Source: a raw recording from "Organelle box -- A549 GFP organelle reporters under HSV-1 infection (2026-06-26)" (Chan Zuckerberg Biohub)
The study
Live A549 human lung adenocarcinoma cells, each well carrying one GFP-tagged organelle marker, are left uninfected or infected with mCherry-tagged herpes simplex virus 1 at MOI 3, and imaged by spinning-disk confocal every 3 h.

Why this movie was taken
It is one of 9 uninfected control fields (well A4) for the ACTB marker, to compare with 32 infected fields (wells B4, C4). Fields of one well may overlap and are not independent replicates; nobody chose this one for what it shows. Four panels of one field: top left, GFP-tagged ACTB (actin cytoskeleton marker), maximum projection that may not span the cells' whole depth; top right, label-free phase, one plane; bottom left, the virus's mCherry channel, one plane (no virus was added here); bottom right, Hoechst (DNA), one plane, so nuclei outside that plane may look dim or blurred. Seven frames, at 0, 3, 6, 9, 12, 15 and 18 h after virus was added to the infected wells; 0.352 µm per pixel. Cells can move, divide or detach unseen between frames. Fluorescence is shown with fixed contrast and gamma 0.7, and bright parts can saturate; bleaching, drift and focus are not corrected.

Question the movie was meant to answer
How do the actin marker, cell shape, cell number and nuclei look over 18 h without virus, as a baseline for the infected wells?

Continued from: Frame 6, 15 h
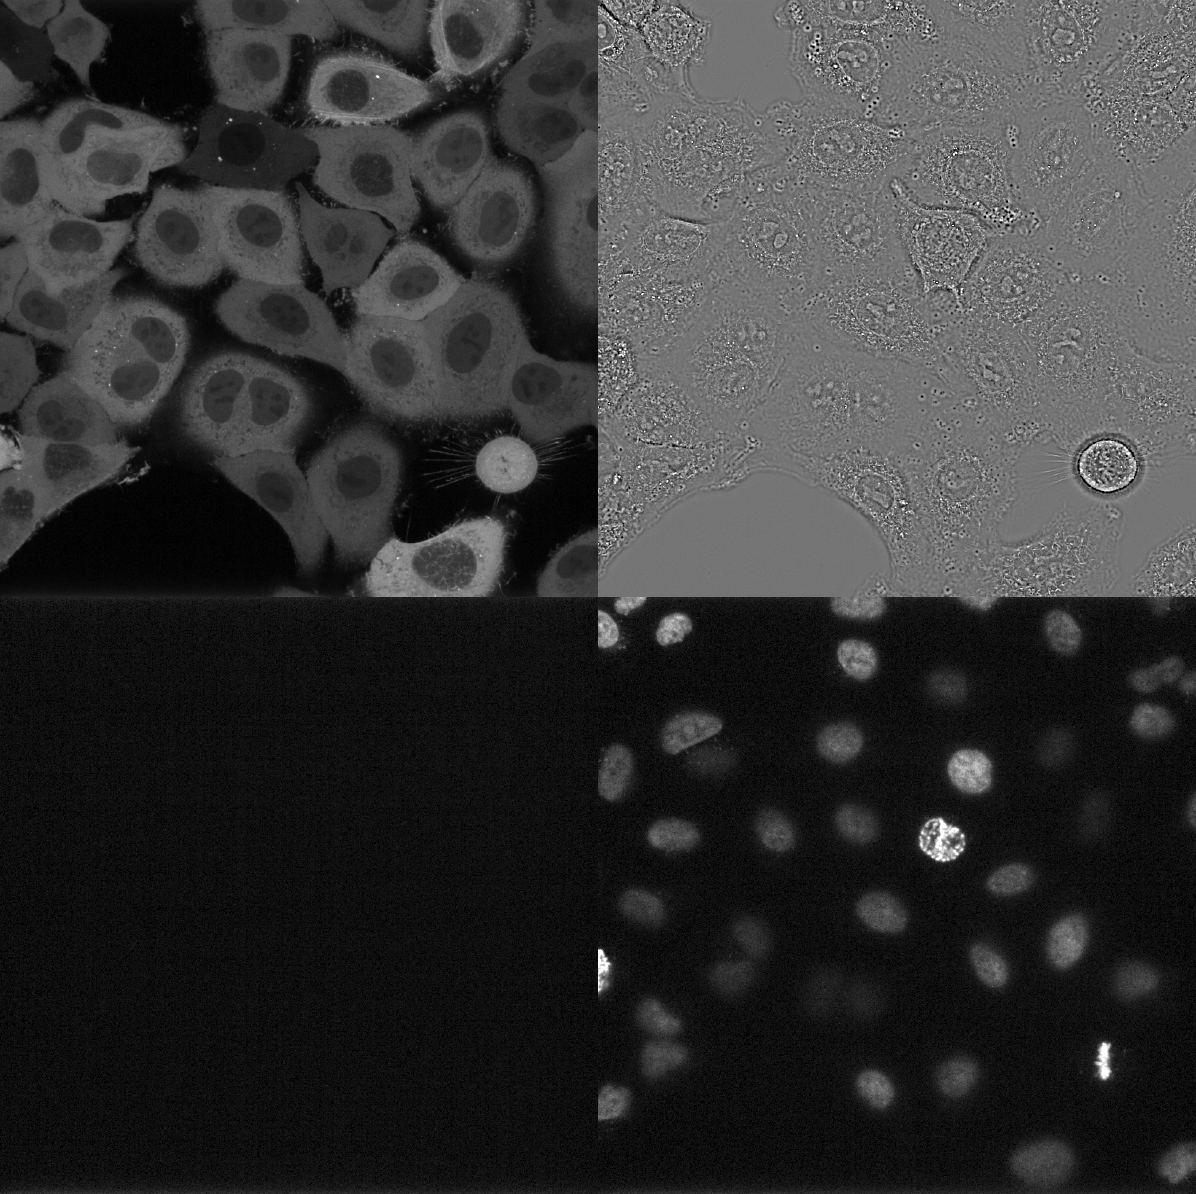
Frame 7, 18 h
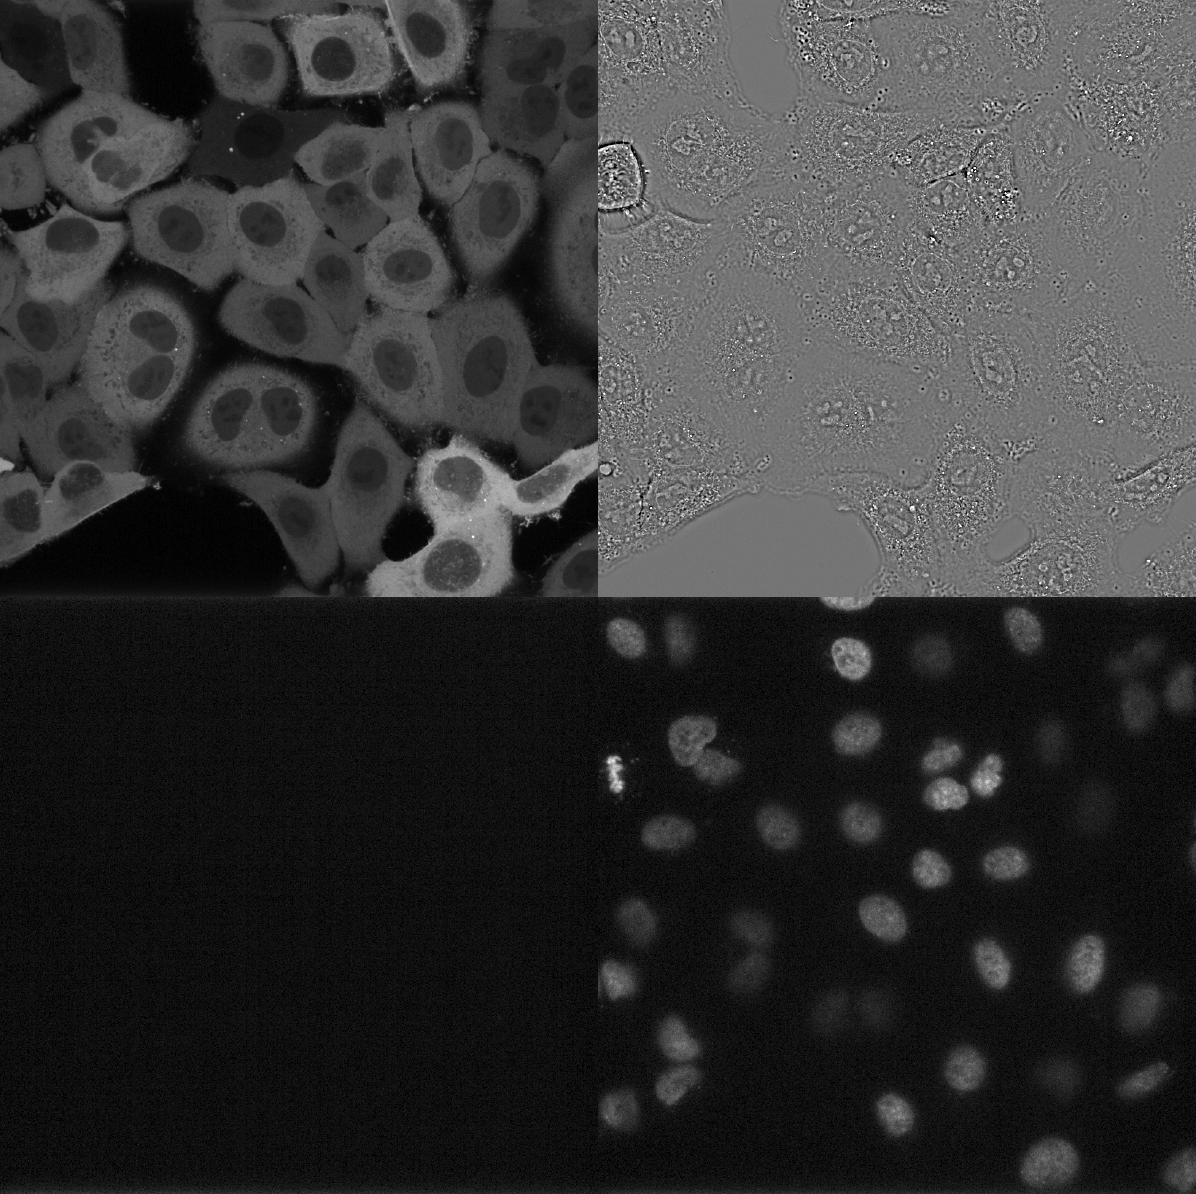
The cells that entered mitosis have divided and are rebuilding the epithelium. The bright sphere has become two bright cells, each with a decondensed nucleus that excludes GFP, lying about 30 µm apart along the axis marked by its plate and retraction fibres. One daughter has spread and regained broad contact with the lower bright cell; the other is elongated and still joined to its sister by a narrow neck.

The prophase cell and its upper neighbour have been replaced by four small cells. ACTB-GFP brightness suggests a dimmer pair from the prophase cell and a brighter pair from the neighbour, which probably divided unseen. Three of the four nuclei remain compact and lobed, as expected soon after mitosis, yet the gaps have mostly closed. At the left margin, another cell has rounded up with a metaphase-like plate.

The lower-left doublets show no internal boundary for a third frame, so they are probably two binucleate cells from failed cytokinesis, though tightly overlapped sisters are not excluded. Cells now cover about 94% of the field. mCherry remains empty, so rounding, contact loss and these paired-nucleus cells all belong to the uninfected baseline.

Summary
Uninfected A549 cells keep this epithelium growing by alternating between flat, migratory interphase and rounded, weakly attached mitosis. Actin turnover is known to drive both the protrusions and the rounding. At 0 h, about 25 nuclei lay in loosely joined groups, two cells were in mitosis and ACTB-GFP marked ruffles at free margins. From 3 to 9 h, cells broke and remade contacts. The large dim cell shed its tether and travelled outward to the field edge, while other cells closed much of the open space.

By 9 h several cells had been replaced by smaller pairs; by 12 h the two pairs near the lower-left margin had respread into doublets without an internal boundary. The upper bright cell had rounded into metaphase by 15 h, held by retraction fibres, and by 18 h two bright cells occupied its place. A prophase-like cell and its neighbour gave way to four small cells over the same interval. Just over 40 nuclei were present at 18 h, through division and entry from outside.

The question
This movie answers the question partly. ACTB-GFP stays mostly diffuse and lower in interphase nuclei, with variable margin ruffles and few resolved stress fibres; mitotic cells fill with it. The lower bright cell's cytoplasmic signal fell by almost half as it spread, and thinning, dilution and bleaching cannot be separated. Cells change from loose groups with wide gaps to a nearly continuous sheet (cell-free area about 38% at 0 h, 17% at 9 h, 6% at 18 h), yet remain mobile. Nuclei increase and are mostly oval, but mitotic (0, 12, 15 and 18 h), lobed and paired nuclei also occur. I saw no widespread rounding or loss of cells, and mCherry stayed empty. Cell entry prevents a growth rate, single-plane Hoechst limits nuclear brightness comparisons, and one field cannot give the range across controls or show a viral effect.

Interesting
First, two lower-left pairs looked separate at 9 h but shared outlines at 12–18 h; an upper-left pair that looked separate at 0 h did so by 6 h. Late furrow regression could produce binucleate cells, as could fusion; tightly apposed sisters could mimic them, as two overlapped central cells nearly did at 6–9 h before separating. Confidence is moderate. Membrane labelling with imaging every few minutes, plus unlabelled and unilluminated controls, would test this and any reporter or light effect.

Second, the lower bright cell's large nucleus carries a mottled ACTB-GFP pattern, clear at 15 h. It could reflect nuclear actin or overlying cortical folds; confidence is low. Confocal z-stacks with a nuclear-envelope marker and a nuclear actin probe would separate these.

Third, the bright cell's retraction fibres predicted where its probable daughters lay, about 30 µm apart and within about 5° of the axis perpendicular to the plate. In other cells such fibres guide the spindle and carry a memory of interphase shape [PMC7614879], so adhesion memory may guide division here too. Confidence is moderate for the alignment and low for causation, from one event. Micropatterned adhesion or laser cutting of fibres would test it.

